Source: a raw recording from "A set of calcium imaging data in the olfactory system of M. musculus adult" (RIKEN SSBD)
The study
In vivo two-photon GCaMP imaging of the adult mouse olfactory system (sensory neuron cell bodies, their axon terminals in glomeruli, and mitral/tufted cells), comparing activity during nasal airflow and during odors at several dilutions.

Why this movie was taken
It is one recording of many, from a series pairing continuous with periodic (sniff-like) airflow; it was not chosen for what it shows and may be uneventful. It films mitral/tufted cells, probably dendrites in glomeruli (inferred), with valeraldehyde 1:1000 and continuous airflow (both inferred from file labels; the odor itself may be pulsed). GCaMP (variant not recorded) brightens as calcium rises. Both panels show the same 509 x 24 µm strip, 0.66 µm per pixel, enlarged 3x. Top: fluorescence in gray, fixed contrast, lightly smoothed. Bottom: dF/F against the mean of 41-46 s, with 4 µm blur: black no change, red +30%, yellow +80%, white +150% or more, blue -25%, cyan -50%. There are 188 frames, 0.106 s apart, each the mean of 3 scans, covering 41.0-60.8 s of a 315 s recording. Stimulus times are not recorded; the first of six odor presentations is put at about 48 s, an estimate from signal timing in sampled trials of the series. No motion or bleaching correction was applied, and detector offset was not subtracted.

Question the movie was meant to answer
Does the calcium signal change along the strip around the estimated odor time under continuous airflow, and if so where, when and in which direction?

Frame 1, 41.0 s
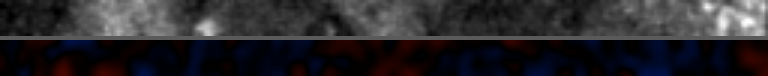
Mitral and tufted cells, the output neurons of the olfactory bulb, are at rest before the estimated odor time. Each typically sends an apical dendrite into one glomerulus, where its tuft receives glutamate from sensory axons that share one odorant receptor. Periglomerular and granule cells inhibit these neurons, so an odor can raise firing in some glomerular units and suppress it in others. GCaMP reports the calcium that enters with spikes and synaptic drive, and it lags behind firing.

In this strip, two broad, diffuse patches of resting fluorescence are probably dendritic tufts packed into glomeruli. Dimmer tissue lies between and beyond them and could be either extraglomerular or glomerular tissue with weak resting signal. A compact bright spot and a cluster of bright spots at one end could be tufted-cell bodies or thick dendrites, but a single optical plane only 24 µm wide cannot settle this.

The experiment asks whether valeraldehyde changes this activity while air flows steadily. Sensory neurons are also thought to respond to air pressure in the nose [PMC8007577], so "rest" here may include airflow-driven input without a sniff rhythm.

The dF/F map shows only faint, scattered rises and falls, with no glomerulus-sized patch active as a unit. This frame lies inside the baseline window, so values near zero are expected and do not mean the cells are silent.

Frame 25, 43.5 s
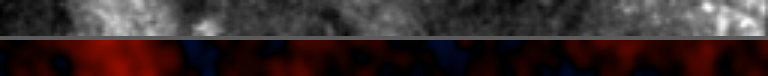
The dendrites in one probable glomerulus, the broad patch beside the compact bright spot, take up calcium together. This patch stays near or slightly below baseline until 43.0 s, rises briefly to about +8% at 43.1 s, and is stronger at 43.5 s, at about +13% averaged over the patch. The compact spot next to it does not rise, and the patch keeps its outline, so tissue movement is a less likely cause. Weaker, patchier rises elsewhere are still close to flicker.

That shared boundary supports the reading of the patch as one glomerular unit. In other bulb studies, sister mitral and tufted cells are synchronised by gap junctions, glutamate spillover and bursting external tufted cells. Such a spontaneous burst, or airflow-driven sensory input, probably explains this rise, since it comes over 4 s before the estimated odor time. That time is uncertain, so an early odor response cannot be excluded. The rise also lies within the baseline window, which lifts the reference and slightly understates it.

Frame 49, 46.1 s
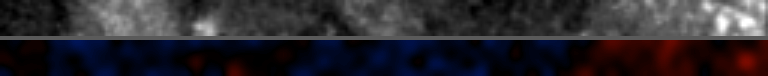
The dendrites of the first probable glomerulus clear their calcium and then burst again. They return to baseline by 44.0 s, hover near or slightly below it, and rise once more as a block at 45.5-45.6 s, to about +15%, at least as strongly as at 43.5 s. By 45.8-46.0 s they have fallen to -7 to -9%. This is therefore recurrent, brief activity with no sustained drive. Calcium pumps and exchangers probably restored resting calcium each time the burst or synaptic input ended, and so fast a fall would need a fairly fast GCaMP. The compact spot beside it shows no matching transient on either occasion, which argues against a focus shift.

At 46.1 s a different region, the bright cluster and the diffuse tissue next to it, rises together by roughly 5%, while the first glomerulus stays slightly low. These units therefore need not fluctuate together, as expected if each has its own input. The new rise is tentative, because it is close to this region's ordinary fluctuation. Spontaneous or airflow-driven activity remains likelier than an odor response.

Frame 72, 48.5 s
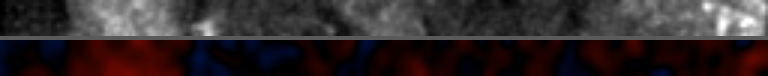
The probable glomeruli keep taking up calcium in brief, separate bouts, with no sustained response by 48.5 s. The diffuse tissue beside the bright cluster brightens as a block at 47.4 s, reaches about +11% at 47.7 s and is near baseline by 47.9-48.1 s. The cluster hardly joins in, so my earlier grouping of the two as one region looks doubtful; the diffuse tissue is probably its own dendritic tuft. A rise confined to it is also harder to explain by a focus shift of the whole strip.

The first glomerulus rises to about +10% at 47.5 s, while the diffuse tissue is also up, dips to about -6% at 47.7 s and rises again to about +9% at 48.5 s. The compact spot beside it follows none of this. Because the two units rise together as well as apart, independent bursts or airflow-driven input explain them at least as well as interglomerular inhibition. Although the last rise falls near the estimated odor time, it is smaller than the earlier bouts in this glomerulus, so only persistence or growth would favour an odor response.

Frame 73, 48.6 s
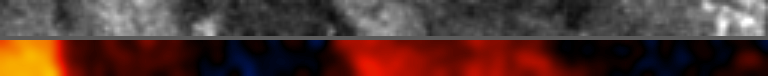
Valeraldehyde has probably reached the epithelium, and some glomerular units now respond strongly. Between 48.5 and 48.6 s, dendrites in the dim tissue at the end beyond the first glomerulus jump from baseline to about +60%, while the second diffuse patch reaches about +25% and its dim neighbour about +17%. The neighbour may be a separate glomerulus. Sensory axons carrying responsive receptors probably release glutamate there, driving spikes and calcium entry almost together.

The first glomerulus simply stays at about +8 to +9%, within the range of its earlier bouts. The compact spot and bright cluster stay near baseline and in place, and the sharp border with the first glomerulus argues against motion or a focus shift. Low resting fluorescence enlarges dF/F at the dim end, but its raw brightening is clear.

Some of the tissue that is dim at rest is therefore probably glomerular. Timing and size favour odor, but persistence is still untested.

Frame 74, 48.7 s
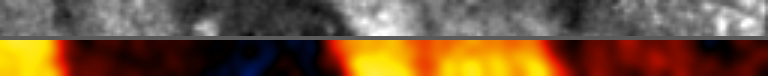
The odor response is building, and the mitral and tufted dendrites of the second diffuse patch and its neighbour are catching up with the unit at the far end. In about 0.1 s these two climb from about +24% and +17% to about +76% and +66%, while the end unit slows, going from about +60% to +80%. The end unit therefore leads by roughly one frame. Stronger or earlier sensory input could explain this, since higher receptor affinity usually shortens latency, but GCaMP lag hides the exact onset of spiking.

A weaker seam of about +43% now separates the patch from its neighbour, supporting two adjoining glomeruli driven in parallel. The first glomerulus stays near +6% and the compact spot near baseline, so the input remains selective. The diffuse tissue beside the bright cluster reaches about +15%, just above its largest earlier bout of about +11%, so it may be starting to join. Slight dips near the compact spot are within flicker, so lateral inhibition is not yet evident. Continued growth strengthens the odor reading.

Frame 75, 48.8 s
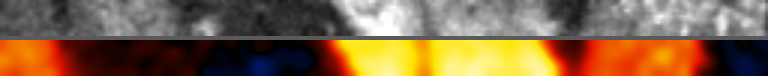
The odor response now spreads to a later-recruited glomerular unit while the earliest one passes its peak. Mitral and tufted dendrites in the diffuse tissue beside the bright cluster jump from about +15% to +50%, roughly two frames behind the end unit. Weaker or slower receptor input, or slower local excitation, could explain the delay; in other mouse work, glomeruli answering the same odorant also differ in onset latency [PMC8059884]. The bright cluster stays near or just below baseline, and this sharp border supports the earlier view that the diffuse tissue is a separate tuft.

The second patch and its neighbour still climb, to about +100%, with their seam lagging. The end unit instead drops from about +80% to +50%. Its spiking has probably slowed, through periglomerular inhibition or a brief first burst, although a local focus change cannot be excluded from one frame. Bleaching or whole-strip movement would not produce these opposite changes.

The first glomerulus remains near +5%. The dim tissue between the compact spot and the second patch averages only about -2%, which is no evidence for lateral inhibition.

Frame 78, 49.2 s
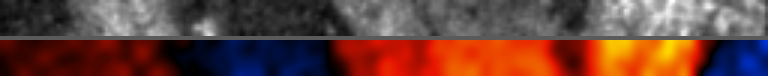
The first volley of the probable odor response is ending, and the glomerular units decay in roughly the order they were recruited. Mitral and tufted dendrites in the end unit drop steadily to below +10%, so its earlier fall was not a one-frame focus change. The second patch and its neighbour hold near +90 to +100% until 49.0 s, then fall to about +26% and +42%. The late diffuse tissue climbs to about +75% by 49.0-49.1 s and only then declines, to about +55%. This staggered sequence suits brief bursts ended locally by periglomerular or granule-cell inhibition, or a short pulse of sensory input. Calcium clearance and GCaMP unbinding set the slowest possible fall in firing.

The bright cluster meanwhile dips to about -10% overall, deepest on its bright spots, which keep their positions. That makes real suppression more plausible, through lateral inhibition or reduced excitatory input. The dim tissue beyond the compact spot also falls, to about -7%, while the spot itself changes by only about -3%. The first glomerulus rises briefly to about +15% at 49.1 s, within its earlier range.

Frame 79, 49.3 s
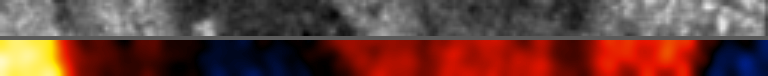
The end unit fires again, harder than in its first volley, while the other responding units continue to decay. Its mitral and tufted dendrites go from below +10% to about +110% in a single frame, against a first peak near +80%. Calcium had almost returned to baseline, so leftover signal from the first volley explains little of this size. The whole unit brightens together up to a sharp border with the first glomerulus, as expected if excitation spreads among sister cells that share a tuft.

Odor drive to this unit has therefore probably continued or returned. That favours either a first burst cut short by local inhibition, then a second as inhibition relaxes, or a second pulse of sensory input. External tufted cells could supply such rhythmic bursting.

The second patch and its neighbour fall to about +20%, and the late diffuse tissue to about +30%. The bright cluster eases from about -11% to -6%, and the dim tissue beyond the compact spot also recovers. If these decreases are suppression, they weaken as the neighbouring units quieten.

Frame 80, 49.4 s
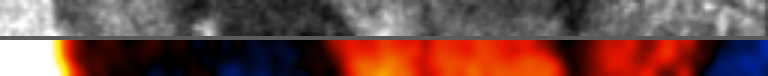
The second volley is now recruiting more glomerular units, in the same order as the first. The mitral and tufted dendrites of the end unit take up still more calcium, reaching at least +150%, where the map saturates. The second patch and its neighbour stop decaying and climb from just over +20% to about +44% and +38%, again about one frame behind. The diffuse tissue beside the bright cluster is still drifting down, to about +25%; it also joined last in the first volley.

This repeated lead suggests that the units follow offset versions of one rhythm. The volleys start 0.6-0.7 s apart, so a shared drive is likely, perhaps pulsed odor or residual breathing reaching the epithelium, although coupled bulb circuits could also produce it. No comparable rhythm was visible in these units before the odor, so steady breathing-linked pressure alone is a weaker explanation. Two cycles cannot decide this.

The first glomerulus stays near baseline although the end unit beside it is at its brightest, so scattered light contributes little there. The bright cluster is again slightly lower, near -9%.

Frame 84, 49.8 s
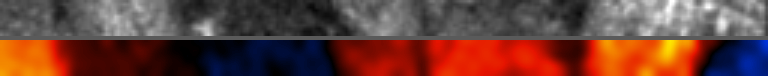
The second odor volley has passed through the same glomerular units in the same order, so this rhythm now has two complete cycles. Calcium peaks in the end unit at 49.4-49.5 s, in the second patch and its neighbour at 49.5-49.6 s, and in the late diffuse tissue at 49.6-49.7 s, each about 0.6-0.7 s after its first peak. A shared drive with repeatable delays, set by receptor input or local circuits, explains this best.

Only the end unit's mitral and tufted dendrites respond much more strongly than before. The others return to about +95% and +70%, so odor input has not simply grown everywhere. The second patch and its neighbour then fall to about +20-30% within 0.2 s, which implies that firing drops abruptly, perhaps through local inhibition. The end unit still holds about +50%.

The first glomerulus sits near +8%, within its earlier range. The bright cluster deepens again to about -13% at 49.5-49.7 s, with its outer part near -17%, and is easing to -10% by 49.8 s. It has now dipped with each excitation of its diffuse neighbour and partly recovered between them, so phasic suppression is possible. The recovery was small, however, and focus drift is not fully excluded.

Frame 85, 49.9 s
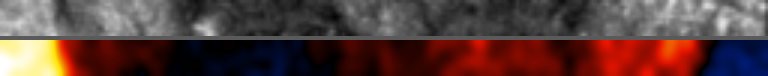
The end unit opens a third volley while the units that follow it are still recovering from the second. Its mitral and tufted dendrites jump from about +50% to roughly +130% in one frame. This onset comes about 0.6 s after the last, close to the earlier interval, so a recurring drive looks likelier than chance bursts. Pulsed odor, residual breathing or a local bulb rhythm could each supply it.

Calcium had not cleared before this volley, so part of the new level is carried over and the added rise is smaller than at 49.3 s. The higher level therefore does not by itself show stronger firing.

The second patch falls to about +7%, its neighbour to about +15% and the late diffuse tissue to about +26%. Their decay while the end unit fires fits its usual one-frame or longer lead, but they have yet to join this volley. The bright cluster eases to about -8% as its diffuse neighbour declines, and the weaker decrease in the dim tissue beyond the compact spot has almost gone.

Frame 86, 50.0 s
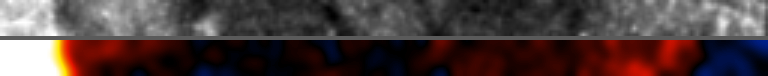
The end unit is now out of step with its usual followers. Its mitral and tufted dendrites take up still more calcium and reach the map's +150% limit across the unit. The second patch falls to baseline, its neighbour to about +5% and the late diffuse tissue to about +14%. In the second volley, the patch and neighbour were already climbing one frame after the end unit fired; here they are still losing calcium.

The followers may simply join later, or inhibition may be holding them down while stronger receptor input keeps the end unit firing. One late frame cannot separate these.

The first glomerulus stays near +8%, within its earlier range. Light scattered from the bright end unit is a poor explanation, because the glomerulus was at or below baseline at 49.5 s, when the end unit was just as bright. The bright cluster is at about -5%, so its decrease is fading as its diffuse neighbour quietens.

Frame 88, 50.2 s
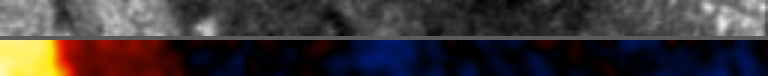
The third volley now looks confined to the end unit, because the units that followed it twice have fallen silent instead of joining. Mitral and tufted dendrites in the end unit stay near the map's limit at 50.1 s, then drop to about +107%. By now, three frames after its onset, both earlier volleys had reached the late diffuse tissue; here that tissue drops from about +14% to baseline, and the second patch sinks to about -8%.

Sensory input has perhaps fallen below what the followers need, while more sensitive receptors still drive the end unit. The patch's undershoot also allows inhibition outlasting the burst, but it is small.

The bright cluster recovers to about -4% as its diffuse neighbour quiets, consistent with lateral inhibition easing, though focus drift remains possible. The first glomerulus reaches about +13% across its width. That size is within its earlier bouts, but it has been raised by about 8% on average since 48.6 s, far longer than any earlier bout lasted, so weak recruitment is likely.

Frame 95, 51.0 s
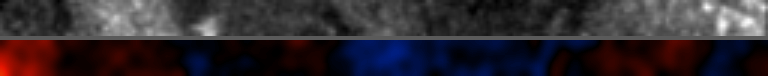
The odor response is winding down, and no fourth volley comes. Mitral and tufted dendrites in the end unit clear calcium smoothly, from about +107% to +52% by 50.4 s, +24% by 50.8 s and +16% by 51.0 s. The rhythm predicted another onset near 50.5-50.6 s, so the recurring drive has probably stopped or fallen below threshold, through odor ending, receptor adaptation or local inhibition. This smooth decline is mostly calcium extrusion and GCaMP unbinding, perhaps with some residual firing.

The second patch stays at about -6 to -9% and its neighbour at about -3 to -5%, while the compact spot stays near baseline. After-burst inhibition, or loss of the airflow-driven activity included in baseline, could hold these units down; a local focus change remains possible.

The first glomerulus falls towards baseline as the end unit fades, consistent with weak recruitment that has ended. The late diffuse tissue regains only about +5%, patchily, within its pre-odor range, while the bright cluster is close to baseline.

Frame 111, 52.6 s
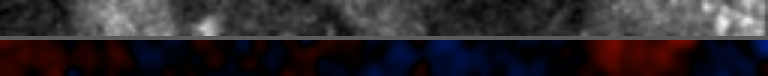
The bulb output cells are settling back to low-level activity, and no new odor volley appears. Dendrites in the end unit lose their remaining calcium slowly, from +16% to about +8% by 51.5-51.8 s and about +7% at the end. After the first volley, this unit fell from about +80% to below +10% within 0.5 s, so the slow tail is not simply the sensor's limit. Weak continued firing, or slower clearance after a larger calcium load, could explain it.

The second patch stays at about -5 to -9% and its neighbour at about -3 to -6% until about 51.7 s, then both drift partway back. A depression lasting some 2 s fits prolonged inhibition or reduced sensory drive. The near-constant compact spot makes a shift of the whole strip less likely.

The late diffuse tissue is near baseline at 51.3-51.7 s, then fluctuates around +6% from 51.8 s while the bright cluster stays flat or slightly low. This is as weak as its pre-odor bouts but lasts longer, so spontaneous or airflow-driven activity has probably resumed there. The first glomerulus alternates between small rises of about +7%, at 51.7 and 52.4 s, and dips of about -7%, at 51.2 and 52.2 s.

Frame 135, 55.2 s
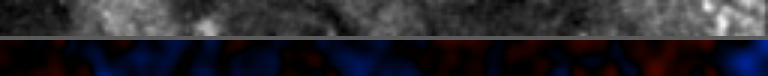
The output neurons have returned to low, uncoordinated activity, with no sign of another odor volley. Mitral and tufted dendrites in the end unit keep a trace of about +4 to +6% until roughly 54.1 s, then fade to near baseline, so any residual firing or slow calcium clearance is nearly over.

The late diffuse tissue ends its prolonged bout between 53.3 and 53.5 s and then only flickers. The first glomerulus dips to about -7% at 53.0-53.1 and 54.7-54.8 s, with a rise to about +6% at 53.9 s, strongest on the side nearest the end unit. It shows no steady relation to the diffuse tissue over the record so far, which gives no support to interglomerular inhibition between them; independent fluctuations are the simpler reading.

The second patch averages about -3% while its neighbour is back at baseline, so depression probably outlasts the odor response longer in the patch. The bright cluster's dip at 55.2 s is strongest at its outer edge, about -9%, and has yet to persist.

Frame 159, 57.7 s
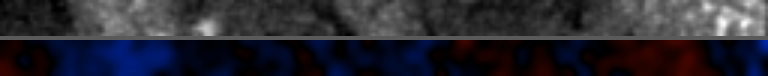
The output neurons stay in low-level, uncoordinated activity, and no odor volley returns. Dendrites in the end unit remain near baseline, so its calcium load now appears cleared.

The first glomerulus stays low as a block, mostly at -5 to -11%, from 55.3 to 56.1 s, recovers to about baseline by 56.2 s and slightly above it at 56.9 s, then dips again to about -9% at 57.7 s. Its repeated recovery argues against bleaching and suggests that background firing, perhaps airflow-driven, pauses and resumes. The late diffuse tissue is near +5% during these dips, but both are close to baseline at 56.5 s and slightly raised at 56.9 s. With no consistent opposition, independent fluctuations fit better than direct inhibition between the two units.

The second patch touches baseline at 55.7-55.9 and 56.9 s before slipping to about -8% at 57.4 s, while its neighbour is slightly above baseline. A small depression therefore still returns in the patch alone. The bright cluster's outer dip disappears by 56.5 s and was not sustained suppression.

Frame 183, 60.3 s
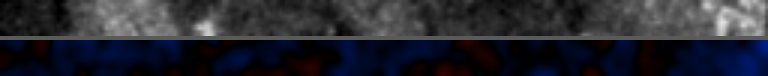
The output neurons end this interval in weak, unsynchronised activity, with no new odor volley. The first glomerulus's dendrites keep swinging as a block: they fall to about -16% at 57.9 s, the deepest dip of the record, recover by 58.1-58.2 s, dip to about -12% at 59.3 s and rise to about +9% at 59.5-59.7 s. These are brief pauses and bouts, probably in spontaneous or airflow-driven input. The late diffuse tissue falls to about -7% at 58.7 s, regains about +5% at 59.0-59.1 and 59.4-59.8 s and is near or slightly below baseline by 60.3 s.

The second patch sinks again to about -7 to -8% at 58.6-58.9 s and only touches baseline at 59.1 and 59.4 s, while its neighbour stays near baseline, so its small depression has not clearly ended. The bright cluster runs at about -3 to -9%, lowest at its outer edge near 59.4 s, and stays low after its neighbour quiets; focus drift or bleaching explains this as well as inhibition.

Within this window, then, the probable odor response was selective and mainly excitatory: three volleys in the end unit, two in its followers, then calcium clearance. Suppression remains unproven, and one trial cannot confirm odor as the cause.

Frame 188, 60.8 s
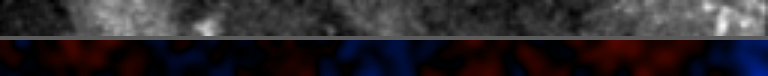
The output neurons are still weakly active, and no odor volley returns before this excerpt ends. The first glomerulus's dendrites dip together to about -8% at 60.4 s, then recover to slightly above baseline by 60.7 s. The late diffuse tissue goes from about -1% to +7% in one frame at 60.6 s and holds near +5%, resembling its pre-odor bouts. The second patch's neighbour is raised by only about 2 to 4% from 60.5 s, close to flicker, and the end unit, which led every odor volley, stays near baseline. This looks like ongoing spontaneous or airflow-driven input, not a renewed odor response, though focus shifts could contribute to changes this small.

The second patch is slightly low again while its neighbour is not, so I cannot say that its small depression has ended. The bright cluster nearly reaches baseline at 60.7 s before dipping again at its outer edge, which makes bleaching less likely than I suggested and leaves focus movement or fluctuating activity.

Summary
Mitral and tufted cells receive glutamate from olfactory sensory axons in glomeruli and carry the bulb's output, while local interneurons limit their firing. GCaMP reports the resulting calcium entry with a lag. The strip probably crosses several dendritic tufts, though cell types and glomerular borders are inferred.

Before 48.5 s, single units showed brief, weak bouts of about +10 to +15%, most clearly the first glomerulus at 43.5 and 45.5 s, probably spontaneous or airflow-driven. At 48.6 s, the end unit, the second patch and its neighbour took up calcium abruptly; the diffuse tissue beside the bright cluster joined strongly at 48.8 s. A second volley began at 49.3 s and recruited the same units in the same order. A third, at 49.9 s, stayed in the end unit. The followers were near or below baseline by 50.2 s, while the end unit cleared its calcium slowly until about 54 s. Weak, unsynchronised activity then continued to 60.8 s.

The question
The movie answers this partly. Calcium clearly changes near the estimated odor time, mainly upward, and only in some units. From 48.6 s the end unit rises to about +80%, then to at least +150% in later volleys. The second patch and neighbour reach about +100% at 48.8-49.0 s, and the late diffuse tissue about +75% at 49.0-49.1 s; 48.7 and 49.5 s show the pattern. The compact spot does not respond. The first glomerulus is raised by only about 8% on average from 48.6 to 50.2 s, but for longer than any of its other bouts, so it is probably weakly recruited. The bright cluster falls to about -13% at 49.5-49.7 s. The second patch sinks to about -8% by 50.2 s and stays low past 51.5 s. A paired recording of the same strip with sniff-like airflow shows the same leader, followers and decreases, starting at about 49.3 s, which supports a stimulus-linked response. Without recorded stimulus times or a no-odor control, odor is the probable cause, not a proven one.

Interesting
1. The volleys recur every 0.6-0.7 s despite the continuous-airflow label. In the paired sniff-like recording, most units followed the 0.6 s airflow cycle throughout. Here they show no clear rhythm of that kind before the odor, so breathing-linked pressure alone is unlikely. Pulsed odor, odor carried by residual breathing, or a bulb rhythm could pace the volleys. The recurrence is clear, but three cycles cannot identify the pacemaker. Record respiration, nasal pressure and odor concentration, then block glutamate receptors locally.

2. The end unit leads twice by about 0.1 s, then fires without its followers. The paired recording repeats this lead and the dropout of the followers at the third volley. More sensitive receptors, adaptation of the followers' input, or inhibition of the followers could explain this. I am confident of the sequence but not the cause. Low resting fluorescence enlarges the end unit's dF/F; in raw brightness its first volley is smaller than the second patch's and its second is larger. Image sensory terminals and output dendrites together across dilutions, with and without GABA receptor blockers.

3. The bright cluster dims while its diffuse neighbour is excited, and the second patch stays low after its volleys. Both effects recur in the paired recording, and here the cluster's spots keep their positions and the compact spot stays within about 3% of baseline during the volleys, so focus drift is less likely than real suppression. Its mechanism is open: lateral or after-burst inhibition is possible, but in other mouse work suppressed mitral/tufted calcium signals were nearly always matched by reduced glutamate input [PMC8059884]. Confidence is moderate for the decreases and low for the cause, because the cluster also dips at other times. Image glutamate and calcium together with a calcium-insensitive reference label, and silence interneurons.

